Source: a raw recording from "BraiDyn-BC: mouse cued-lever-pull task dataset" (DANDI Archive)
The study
The collection links cortex-wide calcium activity to behaviour while 25 water-restricted, head-fixed mice learn over 15 sessions to pull a lever with the right forelimb within 1 s of a tone and hold it for water.

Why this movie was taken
It samples training day 7 of 15 in awake female mouse VG1-GC#52 (VGluT1-Cre::Ai162, 117 days; 28 of 67 trials rewarded). GCaMP6s in excitatory neurons is imaged through intact skull, giving population signals, not single cells. Olfactory bulbs top, visual cortex bottom, left hemisphere left. Left panel: blue-excited fluorescence, fixed contrast. Right panel: blue minus violet dF/F against each pixel's 25th percentile in the clip, -5.3% (black) to +21.3% (white); brighter is more active, some vessel signal may remain. 199 frames, 0 to 59.4 s, about 0.3 s apart, each averaging 9 raw frames. No spatial scale. Tones (0.2 s): 3.9 and 50.3 s (missed), 25.8 s (successful pull); water 26.7 s. Lever pulls begin at 7.4, 11.7, 15.7, 20.2, 26.6 (to 28.8), 29.2, 30.1, 31.7, 33.8, 36.3, 40.1, 44.8, 53.1 and 57.8 s. Lick contacts accompany nearly all pulls and also occur at 0.9, 3.4 and 49.3 s.

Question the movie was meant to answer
How, if at all, does activity across dorsal cortex change around tones, pulls, licking and water, and where?

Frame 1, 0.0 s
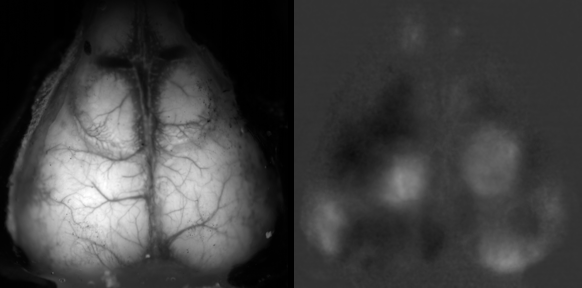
Excitatory neurons across both hemispheres of the dorsal cortex are being read out through GCaMP6s, which brightens as calcium enters spiking cells. Each patch pools many neurons and their processes, mostly in upper layers. Behind the olfactory bulbs lie frontal and motor areas, then somatosensory cortex, with retrosplenial cortex along the midline and visual cortex at the back. Surface vessels and the midline sinus supply and drain this tissue; their haemoglobin absorbs light, hence the violet correction. Motor cortex normally helps drive the opposite limb through descending pathways, while touch and body-position signals return via thalamus to somatosensory cortex. The right-forelimb pull therefore tests whether left sensorimotor cortex leads, or whether tone, licking and water engage both hemispheres.

No listed event has occurred yet, but the cortex is already unevenly active. Calcium is raised in a compact left medial parietal or hindlimb/trunk somatosensory patch, a broader right patch farther forward, right posterior visual cortex and left posterolateral cortex, while left frontolateral cortex sits below its baseline. This asymmetry probably reflects ongoing spontaneous activity or unrecorded movement. Because GCaMP6s decays slowly, some signal may be left over from before the clip. Area names are estimates from position.

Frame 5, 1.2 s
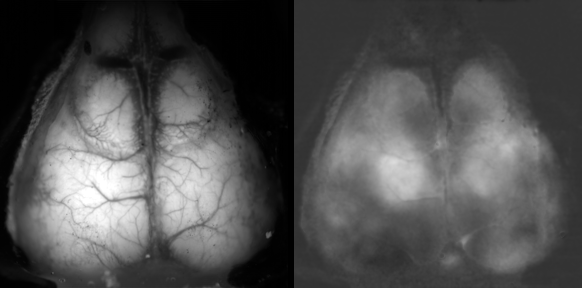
Cortical excitatory neurons switch from a quiet, patchy state to a broad bilateral activation around the lick contact at 0.9 s, with no tone or lever pull. The initial patches fade through 0.6 s, with only faint frontal signal emerging on both sides. By 0.9 s calcium is up across nearly all of dorsal cortex, with visual and posterolateral areas prominent. By 1.2 s the posterior signal has eased, while frontolateral and somatosensory cortex climb further, most strongly in the left hindlimb/trunk patch; medial frontal cortex stays lower.

Such breadth fits a change in arousal and body movement, in which thalamic and neuromodulatory input and sensory feedback probably recruit many areas together, rather than a tongue command alone. The faint frontal rise may precede the lick, but 0.3 s sampling cannot establish order. Sharp signal along the midline sinus and veins suggests residual blood or movement signal, which may add to the widespread rise.

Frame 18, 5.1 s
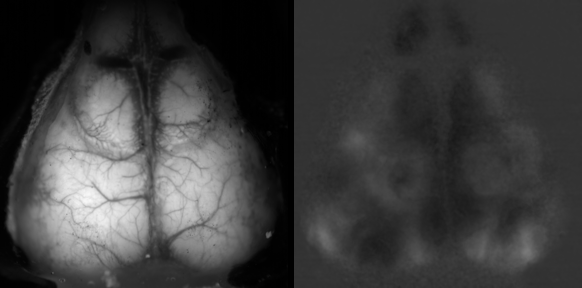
Excitatory neurons across dorsal cortex complete one activation and go through a weaker second one. By 1.8 s calcium peaks in both hemispheres, strongest in the left hindlimb/trunk patch, and the olfactory bulbs have joined. Frontal cortex then quiets first, falling slightly below baseline by 3.0 s while somatosensory and visual areas fade more slowly. The bulbs stay active through 3.0 s, probably because mitral and tufted cells are driven by sniffing as the mouse becomes alert.

After the 3.4 s lick, frontal and somatosensory cortex are active again by 3.9 s, more evenly on the two sides. Since the tone only starts then, the lick or accompanying movement is the likelier cause. The one clear later rise is in left visual cortex, from about 4 to 10% at 4.2 s, which could be a response to the tone or a late phase of the lick episode. Most other areas fall through 4.5 s, so this missed tone adds no cortex-wide response; auditory cortex lies at the lateral edge. By 5.1 s mainly posterolateral and visual patches remain. Blood absorption does rise in the tissue by 2.7 s, but the decline remains after it is subtracted.

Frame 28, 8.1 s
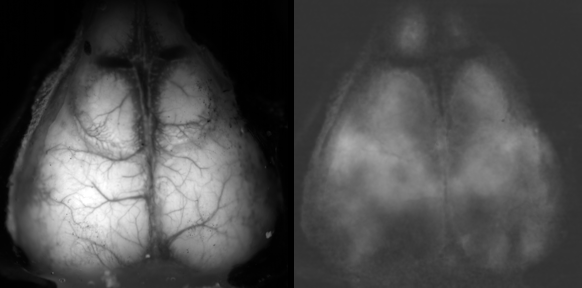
Frontal cortex becomes active on both sides well before the mouse makes its uncued pull at 7.4 s, and the rest of dorsal cortex joins only around the movement. Excitatory activity first sinks below baseline through 6.0 s, most deeply in left visual cortex and the left hindlimb/trunk patch, probably as arousal-related input wanes. By 6.6 s the anterolateral motor areas are strongly active, about 12% on the left and 9% on the right, while parietal cortex stays low, and that pattern holds at 7.2 s. The frontal rise is just as clear before blood correction. Parietal fluorescence, however, is near baseline until the violet signal is subtracted, so the depth of that low is uncertain. In other mice neurons in this region change firing before spontaneous licks (PMC10255067), so this probably reflects preparation, though small unrecorded movement is possible. Its near symmetry argues against a purely right-forelimb command.

By 7.5 s activity spreads widely. By 8.1 s frontal calcium has eased while somatosensory cortex peaks, brightest in a left lateral patch, and the bulbs rise. That order fits sensory feedback following action, with the left bias possibly from the right forelimb. A brief flash in the midline sinus at 7.5 s suggests movement or blood adds to the spread.

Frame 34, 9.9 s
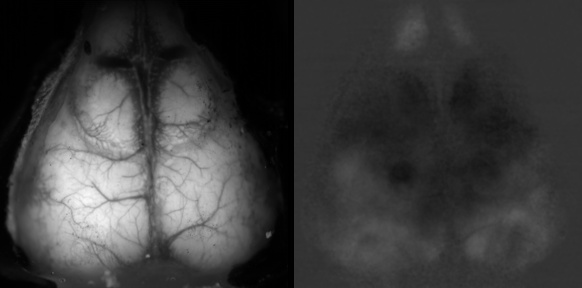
Excitatory activity moves backward through the cortex in both hemispheres after the pull, then largely collapses. Somatosensory cortex eases from 8.4 s while posterolateral and visual areas climb to a peak around 9.0 to 9.3 s. By then frontolateral cortex is already sinking below baseline, and by 9.9 s the low has spread through motor, somatosensory and medial parietal cortex, leaving weak posterior activity. The late posterior phase probably reflects persisting arousal, visual input or continuing body movement, which averaged 1.7 times the session mean from 8 to 10 s; direct spread between areas is not shown.

The left hindlimb/trunk patch peaked near 8%, against 21% in the first lick-related episode, and now falls deepest, so this pull engaged it less. The bulbs also peak near 9.3 s and then fade, fitting a bout of sniffing.

The deep lows probably combine withdrawn excitatory drive with local inhibition. Veins and sinus look dark from 8.7 to 9.6 s only because the tissue is brighter; the sinus is not below its own baseline, and uncorrected fluorescence falls too, so blood explains the low poorly.

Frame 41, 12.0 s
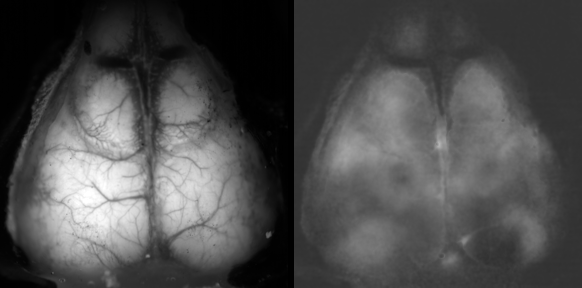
Dorsal cortex repeats the sequence seen around the first pull: frontal excitatory neurons activate on both sides while somatosensory cortex is still suppressed, then activity broadens as the mouse pulls at 11.7 s. From 10.2 s the parietal low deepens into nearly mirror-image patches, including the left hindlimb/trunk area. Visual cortex brightens by 10.8 s, so the low is regional rather than a uniform loss of arousal. It probably reflects reduced body-sensory input during stillness, perhaps with local inhibition.

By 11.4 s anterolateral motor areas are clearly active at about 5%, with a fainter paired retrosplenial strip along the midline, strengthening the case for bilateral preparation, although small unrecorded movements could also drive them. At 11.7 s calcium jumps almost everywhere, but flaring sinus and veins suggest movement or blood inflates the step. By 12.0 s the vessels ease while left lateral somatosensory cortex climbs further and the bulbs rise, again fitting feedback from the right forelimb, plus sniffing. The hindlimb/trunk patches seem to lag their surroundings, but uncorrected fluorescence rises there as fast as beside them, so the lag rests on the violet correction. Central right visual cortex stays low.

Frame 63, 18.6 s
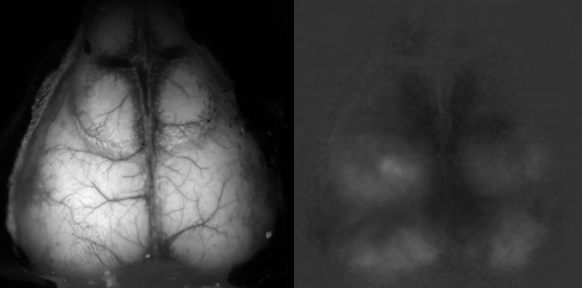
Somatosensory neurons carry the late phase of the 11.7 s pull. By 13.2 s calcium is strongest in a band on each side, with the hindlimb/trunk patches near 14 to 15% and among the strongest. Both hemispheres take part, so this probably reflects postural adjustment and body feedback as well as the right forelimb. Frontal cortex falls to or below baseline by 14.1 s, while the parietal patches fade more slowly. Left visual cortex then surges on its own, from about 6 to 13% by 14.7 s with no listed event, while the right stays near 3%; visual input, an eye movement or spontaneous activity could drive it.

The bulbs stay strongly active at 15.3 s, when cortex is almost quiet, so their drive, probably sniffing, is partly separate from the cortical state.

At 15.3 s, 0.4 s before the next pull, frontal cortex shows no clear rise. This weakens the earlier case for a consistent preparatory signal. By 16.5 s activity is again broad, strongest in somatosensory and right lateral visual areas, with the bulbs only weakly active. Frontal cortex quiets first again; by 18.6 s a left hindlimb/trunk focus and weak visual activity remain, with midline areas below baseline.

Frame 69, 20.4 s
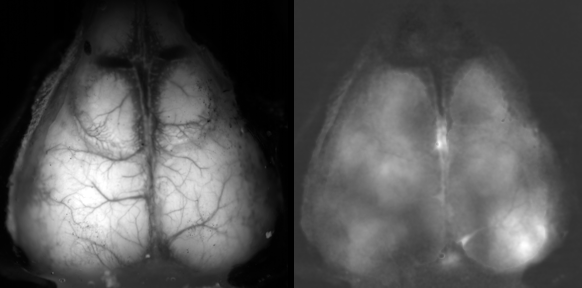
Frontal excitatory neurons again activate about 1 s before an uncued pull, here the one at 20.2 s. Both anterolateral motor areas rise from 19.2 s and hold through 19.8 s, while lateral somatosensory and posterior visual cortex sink below baseline. Three of four pulls now show this lead, so 15.3 s looks more like an exception, or a brief lead missed between sampled views. Body movement on the load sensor averaged only 0.2 of the session mean from 18 to 20 s, so preparation is likelier than an overt movement, though small face or paw movements could escape that sensor. In other mice trained to pull a lever, body movement also falls in the seconds before a pull (PMC9671502). The bulbs stay below baseline, so sniffing probably has not increased.

At 20.1 s, a frame whose averaging may include pull onset, activity spreads across dorsal cortex. This time right visual cortex leads, and by 20.4 s it far exceeds its left counterpart and both somatosensory areas. Input from the left visual field, or an eye movement, could explain that asymmetry; a right-forelimb command would not. The midline sinus and a posterior vein flare too, so blood or movement probably inflates the step, but the patch extends well beyond those vessels.

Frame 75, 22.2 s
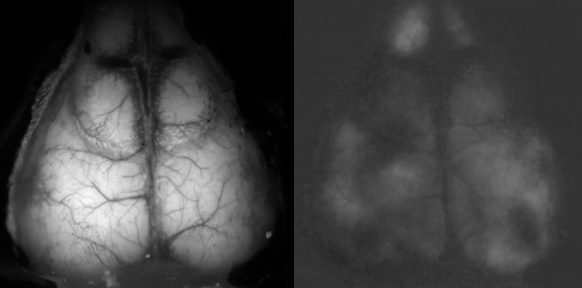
Somatosensory neurons take over from visual cortex as the main site of activity after the 20.2 s pull. Both parietal regions and a left lateral patch, probably forelimb or face cortex, climb to a peak at 21.0 to 21.3 s. The sinus and vein flare has largely gone by 21.0 s, so the continued rise is mainly neural. The left lateral focus again fits right-forelimb or licking feedback, while the strong right parietal response suggests whole-body adjustment, in keeping with body movement of 1.9 times the session mean from 20 to 22 s. The hindlimb/trunk areas rise with their neighbours.

The bulbs switch on from 21.0 s and stay active as cortex collapses, so sniffing probably follows this pull rather than leading it.

By 22.2 s left frontal cortex is near baseline and the right hemisphere keeps more activity. The right visual focus that led is now a low spot among active neighbours, suggesting a brief input followed by local suppression. Blood absorption also rises in the tissue by 22.2 s, but correcting for it makes the fall shallower rather than deeper, so the drop is mainly neural.

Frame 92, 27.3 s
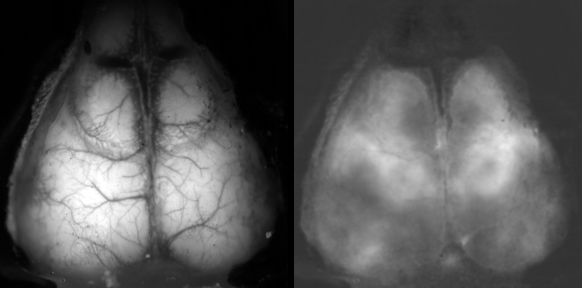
Frontal excitatory neurons activate well before the rewarded tone, so the tone cannot have started this build-up. First, the low at 22.2 s proves to be a pause rather than the final collapse I described: both somatosensory areas surge again to a peak at 22.8 s without a listed pull. The sinus flares at 22.5 s as it does at pulls, so posture or another movement is the probable cause. The areas then fall by 24.0 s. Anterolateral motor areas emerge on both sides from 24.0 s and strengthen to about 5% by 25.5 s, while the left hindlimb/trunk patch and visual areas sink. Body movement averaged only 0.3 of the session mean from 24 to 26 s, so overt movement is an unlikely source. This matches the uncued pulls, so the success may be a self-timed pull that the tone happened to meet, though the tone could still have triggered it.

By 26.1 s, within 0.3 to 0.6 s of the tone, a left posterolateral and visual focus appears, possibly auditory or lateral visual cortex, as frontal activity eases. By 27.3 s, with pull and water, frontal and especially somatosensory cortex are active bilaterally; movement, licking and reward cannot be separated. Vessel flare probably inflates this step. The bulbs stay low, so sniffing probably has not yet increased.

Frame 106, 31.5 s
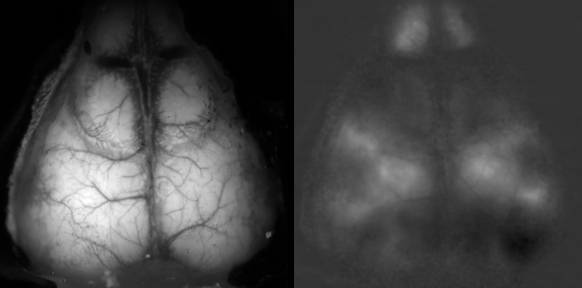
Somatosensory neurons stay active for more than 3 s through the rewarded hold and the pulls at 29.2 and 30.1 s, longer than around most single pulls. The left hindlimb/trunk patch is already near 13% at 27.3 s, while its right counterpart has a dim centre then but becomes the brightest area by 27.9 s, near 19%. The right side remains strongest to 30.9 s, which a right-forelimb signal alone would not predict. Body movement averaged about 2.1 times the session mean from 26 to 30 s, so repeated postural and licking feedback probably sustains both sides. Reward may contribute, but cannot be isolated.

Visual and posterolateral areas are active at 27.9 s, dip by 29.4 s and recover from 30.0 s, when a right lateral focus, perhaps posterior whisker or auditory cortex, also strengthens. Medial frontal cortex joins at 30.0 to 30.6 s with its largest rise so far, 7 to 10% and above the anterolateral areas, so the last pull engages a different part of motor cortex. The bulbs switch on between 27.9 and 28.8 s and stay active, again suggesting sniffing after the pull.

By 31.5 s activity has fallen sharply, leaving somatosensory remnants and a right visual low. Frontal cortex is near baseline just 0.2 s before the next pull, a second exception to the frontal lead, so closely repeated pulls may not need it.

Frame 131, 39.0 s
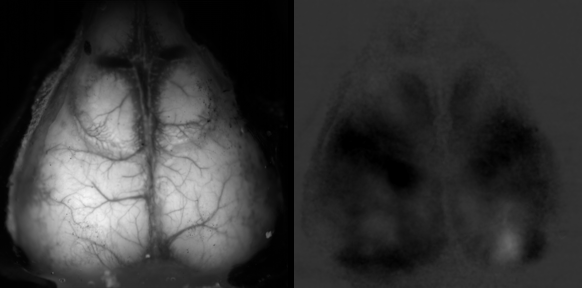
Somatosensory neurons are re-engaged on both sides after each of the pulls at 31.7, 33.8 and 36.3 s, then fall into deep quiet by 39.0 s. At 32.7 s activity is cortex-wide, strongest in right somatosensory cortex, while sinus and veins are darker than the tissue, so vessel brightening cannot explain it. Cortex is only weakly active and the sinus flares just after the 33.8 s pull begins, but by 34.5 to 34.8 s hindlimb/trunk and visual areas reach about 10%. By 35.4 s posterior areas outlast frontolateral cortex, which is below baseline. Anterolateral motor cortex is below baseline at the 33.8 s onset and under 1% just before 36.3 s, so neither pull has a clear frontal lead.

At 36.6 s both hindlimb/trunk patches lead their neighbours, so body areas differ between pulls, probably with posture. The bulbs are near baseline then but active at 37.8 s, again fitting sniffing after the pull.

By 39.0 s the left hindlimb/trunk and lateral somatosensory areas are deeply suppressed, probably from reduced body input and local inhibition. Anterolateral motor areas are relatively spared. A right visual spot that was low at 37.8 s is now active, suggesting local visual input or spontaneous activity.

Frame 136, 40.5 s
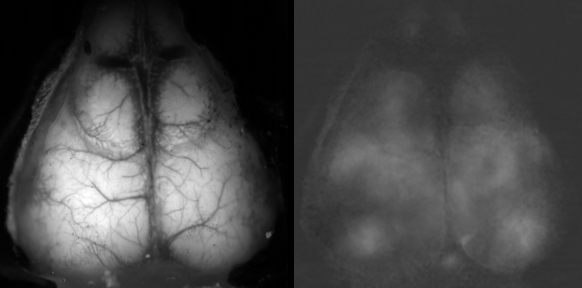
Retrosplenial neurons, along the midline on both sides, activate about half a second before the uncued pull at 40.1 s, much more prominently relative to frontal cortex than before the 11.7 s pull. Anterolateral motor areas rise by only about 1% at 39.3 s and do not build further, so there is hardly a frontal lead. By 39.6 s calcium climbs in a paired strip reaching from medial frontal to retrosplenial cortex, strongest posteriorly at 3 to 5% by 39.9 s, while lateral somatosensory cortex and the left hindlimb/trunk patch remain suppressed. The sinus between the strips stays dark, so vessel brightening does not explain them. Body movement averaged only 0.1 of the session mean from 38 to 40 s. Retrosplenial cortex connects with secondary motor cortex (PMC12014379) and visual areas, so this probably reflects a shift in internal state or visual and orienting signals, with the right visual focus active alongside.

From 40.2 s activity spreads outward as the midline holds near 4 to 5%. By 40.5 s both somatosensory areas are active, with the left hindlimb/trunk patch filling late, and visual foci are bilateral. This again fits feedback from movement. The bulbs are only faintly active.

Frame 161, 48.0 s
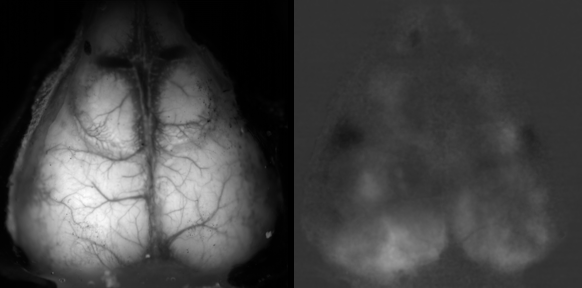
Visual cortex goes from a deep low to the highest activity of this interval across the pull at 44.8 s. After the 40.1 s pull, frontal neurons fall below baseline by 41.7 s while right somatosensory cortex fades and then recovers at 42.9 s, alongside narrow posterolateral foci on both sides. At 44.4 s visual areas are suppressed, especially on the right, with only a faint midline retrosplenial signal. Anterolateral motor cortex shows no clear rise, as before the pulls at 15.7, 31.7, 33.8 and 36.3 s.

By 45.6 s activity is broad, and by 46.2 s visual cortex peaks in both hemispheres at 14 to 16%, staying high to 47.1 s while frontolateral cortex sinks again. Dark vessels argue against vessel brightening as the cause. Body movement averaged 1.7 times the session mean from 46 to 48 s, and in other mice locomotion increases V1 visual responses (PMC5030095), so movement or arousal probably sustains this activity, though eye movements could contribute.

The bulbs peak at 42.0 and 47.1 s after the pulls, but also at 43.8 s with no listed action and little cortical activity, so sniffing is not tied only to pulls. By 48.0 s mainly visual activity remains, left more than right, while mirror-image lateral lows, probably face or mouth cortex, suggest orofacial input has waned.

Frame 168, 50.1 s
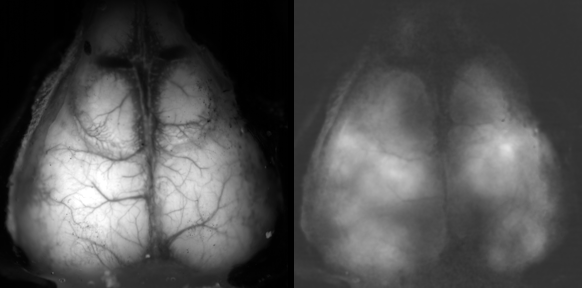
Somatosensory neurons on both sides reach strong activity around the 49.3 s lick, with no lever pull and before the 50.3 s tone. The residual visual activity fades first, with lows in lateral visual cortex by 48.3 to 48.6 s. Faint activity persists in anterolateral motor areas, a weak version of the frontal lead. At 49.2 s, a frame that may include lick onset, calcium rises broadly with left visual cortex brightest. From 49.5 s both hindlimb/trunk areas fill, and somatosensory cortex keeps climbing to 50.1 s as visual cortex eases and midline areas stay low. The sinus flare is gone by 49.8 s, so this later climb is mainly neural.

The left lateral focus also returns, so my earlier right-forelimb reading is weaker: licking, postural adjustment or an unregistered paw movement could drive it. The bulbs, suppressed through 49.5 s, only recover by 50.1 s, again following action. The coming tone will therefore reach an already active cortex, which could mask a small response.

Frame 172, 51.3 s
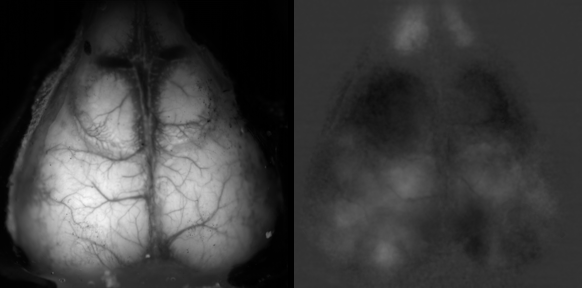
The missed tone at 50.3 s arrives as the lick-related activation is cresting, and frontal excitatory neurons then shut down rather than launch a pull. By 50.4 s visual and posterolateral areas jump by about 5% on both sides, then ease by 50.7 s. Left posterior cortex also rose within 0.6 s of the two earlier tones, at 4.2 and 26.1 s, so a tone response is possible. Three tones, two of them following licks, cannot separate it from the late posterior phase that also follows pulls without sound. Frontal cortex fades by 50.7 s and is well below baseline by 51.3 s, deeper on the left, while the somatosensory areas decline more slowly and the left hindlimb/trunk patch persists.

Both missed tones have now met a cortex leaving a lick-related episode, whereas the rewarded one met rising frontal activity. Motor readiness may therefore matter, but three tones cannot establish it.

The bulbs jump by 50.4 s and stay active through the cortical fall, probably from sniffing; the tone could contribute. By 51.3 s a compact left visual focus stands out against a right medial posterior low, suggesting local visual or spontaneous activity.

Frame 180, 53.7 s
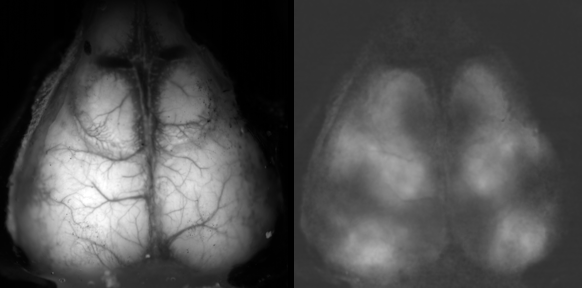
Anterolateral motor neurons on both sides activate about 0.9 s before the 53.1 s pull, a clear return of the frontal lead. Frontal cortex is still deeply low at 51.6 s but strongly active by 52.2 s, so the post-tone shutdown was only a pause. The pull comes 2.8 s after the tone, so it is probably self-timed, though delayed prompting is possible.

Right visual cortex rebounds even more sharply, from a marked low to the strongest activity by 52.2 s, well above the left. Both sides fade by 52.8 s while frontal activity persists, separating this transient from preparation. Left-field visual input, an eye movement or spontaneous activity could explain it.

Meanwhile the parietal body areas form mirror-image lows that start easing before the pull. By 53.4 s activity is broad, with some sinus flare. At 53.7 s the flare has faded, yet somatosensory cortex, including both hindlimb/trunk areas, and visual cortex strengthen, again fitting feedback. The bulbs stay near or below baseline from 52.2 s.

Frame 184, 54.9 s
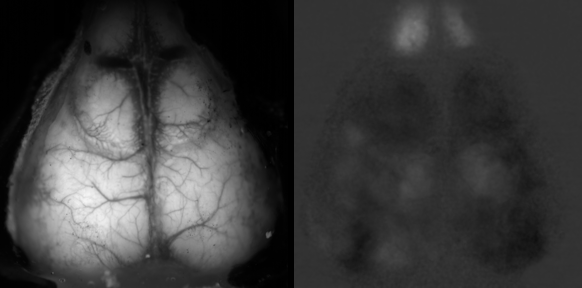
Excitatory neurons end the 53.1 s pull episode with a short somatosensory peak, then shut down across dorsal cortex while the olfactory bulbs switch on. Both hindlimb/trunk areas and the left lateral focus crest at 54.0 s, about 0.9 s after pull onset, just as frontal cortex starts to fade. With no vessel flare, this again fits body and limb feedback outlasting the motor phase. Left visual cortex fades by 54.3 s while the right persists, so the two sides do not lose their drive together.

By 54.6 s frontal cortex is below baseline, and by 54.9 s the low includes lateral visual areas on both sides, leaving only faint parietal remnants and a weak left visual patch. The steep fall probably combines lost sensory input with local inhibition. Blood absorption rises in parietal tissue too, but it has been subtracted and cannot by itself explain a fall of more than 10%. Body movement still averaged 1.4 times the session mean from 54 to 56 s, so simple stillness is not established.

Mitral and tufted cells brighten from 54.0 s and stay high in both bulbs, so a global light change cannot explain the cortical fall. Sniffing after action remains likely.

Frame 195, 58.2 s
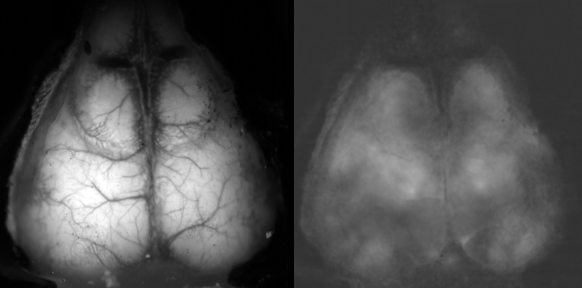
Anterolateral motor neurons on both sides activate weakly about 1.4 s before the uncued pull at 57.8 s, giving modest support for bilateral preparation. They reach only 2% at 56.4 s, dip by 57.0 s and recover to about 2% at 57.6 s, against 6 to 7% before the 53.1 s pull. Body movement averaged 0.4 of the session mean from 56 to 58 s, including the pull onset, so overt movement is an unlikely source. Cortex first sinks to a deep low at 55.5 s. By 56.4 s, with frontal cortex and a left lateral patch active, the left hindlimb/trunk area and a larger right parietal area stay suppressed. By 57.0 s these body-area lows ease as visual cortex on both sides falls sharply, so suppression shifts between regions, probably as sensory input and local inhibition change. Visual quiet also preceded the 44.8 s pull.

At 57.6 s, a frame that may include pull onset, the sinus flares while visual cortex stays low. By 58.2 s activity is cortex-wide, strongest in both somatosensory areas, with visual cortex rebounding; residual vessel signal may contribute. This again fits movement feedback plus arousal.

The bulbs stay active into the early frontal rise, then fade before the pull, so sniffing probably does not drive the pull-related spread.

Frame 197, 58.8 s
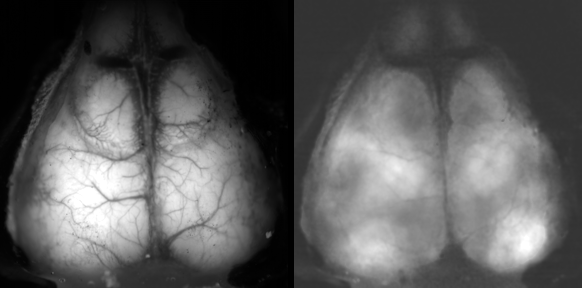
Visual neurons rebound from their pre-pull suppression to among the strongest activity in dorsal cortex about 1 s after the pull began. The right lateral visual area climbs fastest, ahead of its left counterpart by 58.5 s and still moderately above it at 58.8 s, about 18 against 16%, while both somatosensory areas and the left lateral focus also keep rising. The posterior vein brightening seen at 58.2 s is gone by 58.5 s, and vessels are now darker than the tissue, so this climb is mainly neural. As at 44.8 s, quiet followed by a visual surge fits arousal or movement boosting visual activity; the right bias could reflect left-field input or an eye movement, and does not suggest a right-forelimb command.

Frontal cortex gains much less and its medial part stays relatively low, so activity is again weighted toward sensory areas after the action. The bulbs rise on both sides from 58.5 s, after the pull, again probably from sniffing.

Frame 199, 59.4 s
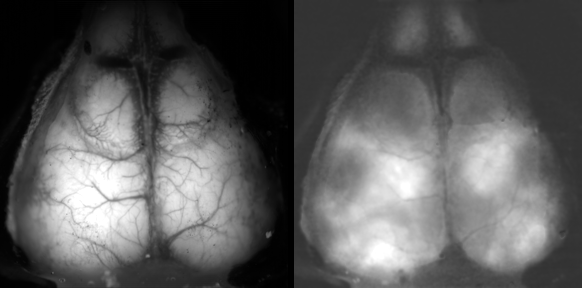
Somatosensory neurons catch up with visual cortex, and the two become the joint main sites of activity. The left hindlimb/trunk area surges to its peak at 59.1 s, about 1.3 s after the pull began, and its right counterpart climbs with it, fitting body feedback that outlasts the motor phase. Both this patch and left visual cortex reach the top of the measured range, about 21%, so they cannot be ranked. Violet-excited light barely changes over the hindlimb/trunk patch, so its rise is mainly neural. A left lateral area, perhaps whisker cortex, stays lower, so the drive is selective.

Right visual cortex eases while a left posterior visual focus rises and holds. The right bias at 58.8 s was therefore partly a difference in timing, which weakens my left-field explanation. Frontal cortex falls by 59.4 s as the bulbs strengthen, again probably from sniffing.

Across the clip, clear bilateral frontal activity precedes five of the 12 pulls that can be separated from earlier activity, and broad somatosensory and visual activity usually follows. A brief left posterior rise after each of the three tones is a possible tone response, but neither it nor any water response can be isolated from movement and licking.

